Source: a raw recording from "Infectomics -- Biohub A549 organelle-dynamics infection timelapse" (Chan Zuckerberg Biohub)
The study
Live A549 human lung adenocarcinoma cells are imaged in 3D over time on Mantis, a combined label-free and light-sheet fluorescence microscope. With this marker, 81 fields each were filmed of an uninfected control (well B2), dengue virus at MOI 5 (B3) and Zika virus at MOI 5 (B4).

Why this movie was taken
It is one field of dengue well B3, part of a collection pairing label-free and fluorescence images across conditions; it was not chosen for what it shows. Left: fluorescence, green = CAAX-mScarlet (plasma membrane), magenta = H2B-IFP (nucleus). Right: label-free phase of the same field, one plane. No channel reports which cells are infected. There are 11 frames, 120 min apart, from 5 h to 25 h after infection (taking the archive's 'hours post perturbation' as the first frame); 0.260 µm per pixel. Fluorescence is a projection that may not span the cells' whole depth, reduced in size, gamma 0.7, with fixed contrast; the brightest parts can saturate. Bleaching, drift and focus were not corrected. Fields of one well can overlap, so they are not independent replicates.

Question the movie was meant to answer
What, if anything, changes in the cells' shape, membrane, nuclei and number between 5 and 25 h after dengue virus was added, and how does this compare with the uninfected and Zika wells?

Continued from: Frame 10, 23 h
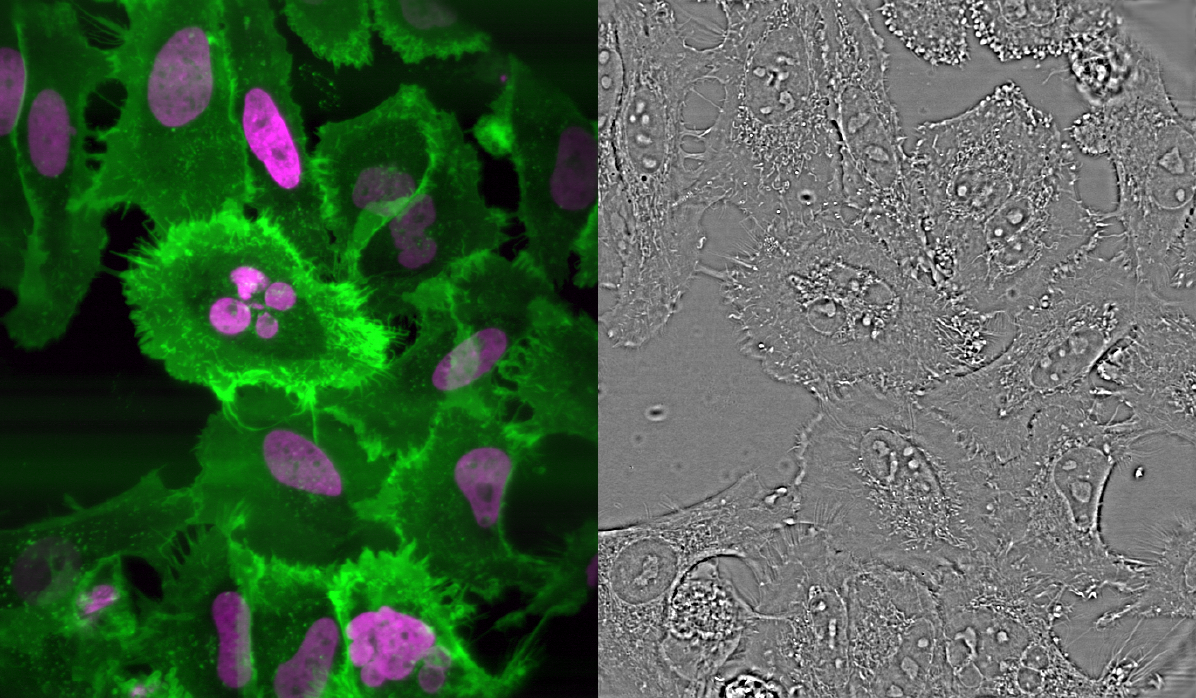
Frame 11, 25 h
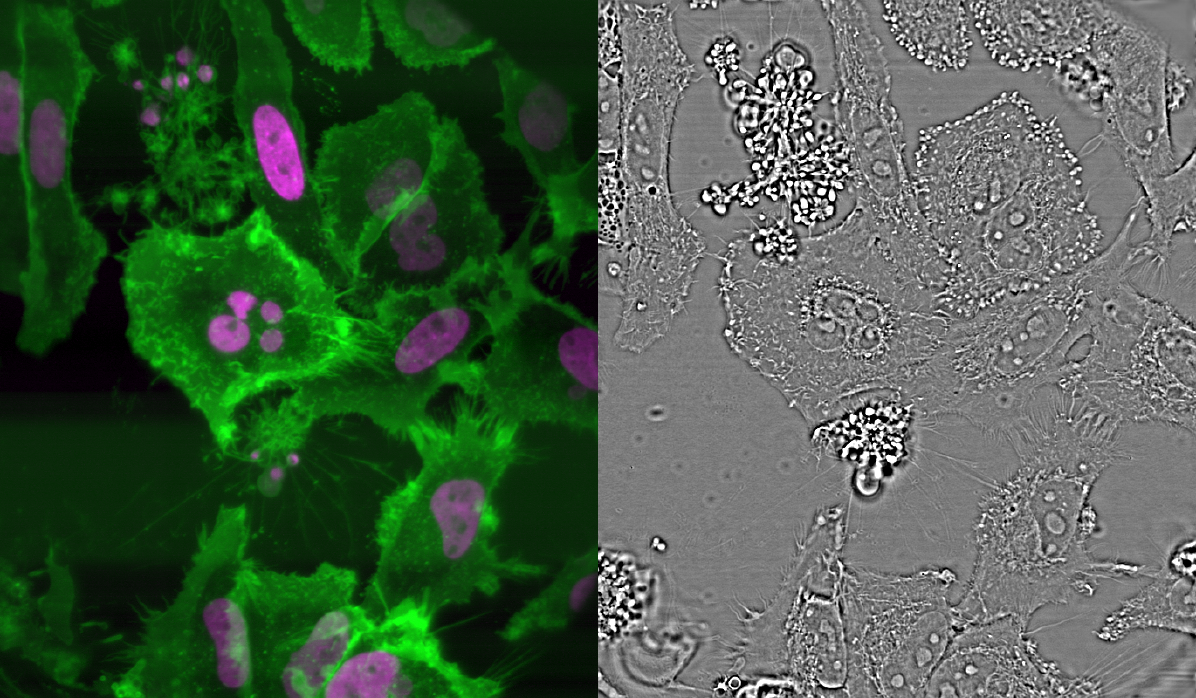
Two previously flat cells have almost certainly died by apoptosis, the clearest loss in this movie. The broad upper-left cell and the cell just below the central one each had a smooth oval nucleus and visible nucleoli at 23 h. Both have collapsed into refractile blebs in phase, with CAAX-mScarlet in tufts and H2B in separate spheres: about five of 8–32 µm² where the upper nucleus had covered 366 µm², and three in the lower cell. Caspase-driven contraction and chromatin fragmentation would explain this; mitosis would not normally scatter chromatin this way. The lower cell has left radiating fibres where it was attached, and its collapse has opened a large gap.

A third spread cell, the large one with a very dim H2B nucleus at the lower left, has also gone from its ground. A granular mass now lies near its former nucleus, so it has probably collapsed too, although withdrawal across the field edge is possible. The ball beside it at 23 h no longer shows H2B and may have lifted off. Membrane-covered ground has fallen from about 72 to 63% of the field in two hours. The central cell survives with its nuclear lobes joined again, so their apparent separation was temporary; abnormal nuclear shape did not predict death.

The late clustering fits dengue toxicity: in other A549 work at 10 MOI, translation-stress signalling was detected by 24 h after dengue infection (PMC2045667). Phototoxicity or ordinary death remain possible, and no channel shows that these cells were infected.

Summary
A549 cells crawl, spread and divide by coupling actin protrusion and contraction to adhesion turnover, while neighbours compete for open ground. From 5 to 19 h this machinery kept working. Cells polarised, turned and exchanged neighbours, and surface blebs came and went. Two probable divisions, by 9 h and between 11 and 13 h, left pairs with rebuilt nuclei; one probable mitotic entry was caught at 11 h, but chromosome separation fell between frames. Division, spreading and immigration raised the membrane-covered area from about half the field at 5 h to nearly three-quarters by 15–21 h.

From 21 h, some cells contracted or became refractile clusters without respreading, and one at the upper right was reduced to specks of H2B. Between 23 and 25 h, two flat cells with smooth nuclei collapsed into blebs, CAAX-mScarlet tufts and scattered H2B spheres, almost certainly by apoptosis, and a third spread cell at the lower left probably collapsed as well. Covered area fell to about 63%. The central cell, lobed-nucleated from 5 h, survived. Dengue is known to remodel ER (PMC8540793) and has been linked to apoptosis in other work (PMC2045667), but no infected cell can be identified here.

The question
The movie answers this partly. Up to 19 h, shape and membrane changes look like ordinary motility, with probable divisions and no clear death. Late change is real: contracted and refractile cells appear at 21 h, some persist at 23 h, and apoptotic collapse with fragmented chromatin is clear at 25 h. Lobed nuclei were present at 5 h, and lobed or multiple nuclei also occur in uninfected and Zika fields, so they are not a late dengue effect. Nuclei in view, including those cut by the border, rose from about 12 at 5 h to about 20 at 15–21 h and fell to about 16 at 25 h, but migration across the field edges prevents a net growth estimate.

In three uninfected fields, refractile clusters were small or isolated and none showed a comparable late collapse; covered area ended at 78–86%. Strongly refractile texture at 25 h occupied about 17% of this field and 13% of another dengue field, against 4–7% in the controls. That second dengue field had bleb clusters from 11 h yet kept dividing and lost no ground. One Zika field also reached about 17%, mainly through rounded, coarse cells, with most nuclei intact. The late change therefore looks greater in the virus wells, but this texture measure includes dividing and coarse living cells, and so few fields from one well per condition cannot show that dengue caused the deaths.

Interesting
1. The central cell kept a multilobed nucleus with probable micronuclei for 20 h, yet outlived smooth-nucleated neighbours, and the lower-right multilobed cell also stayed attached. Such nuclei are evidently tolerated. Altered antiviral sensing through cGAS is a guess, and direct reporters found micronuclei to be weak activators of that pathway (PMC10837050). Lamin, cGAS and dengue-antigen staining after tracking would test it.

2. Both deaths with clearly fragmented chromatin at 25 h were in cells bordering the central cell, but other probable losses, at the upper right and lower left, were not, which weakens the idea of a local focus. Infection spread, death signals or chance could explain the timing. A live dengue reporter plus a caspase sensor, with spatial statistics across wells, would separate infected from bystander death.

3. The presumed daughters shift from side-by-side at 15 h to closely packed by 21–25 h, with a curved CAAX-mScarlet border and a bright wedge across their nuclei. Each keeps its own nucleus and nucleoli, so one cell's sheet sliding over the other is most likely; engulfment has little support. Beading returns around their rim at 25 h. The full 3D stack and faster imaging would confirm this.

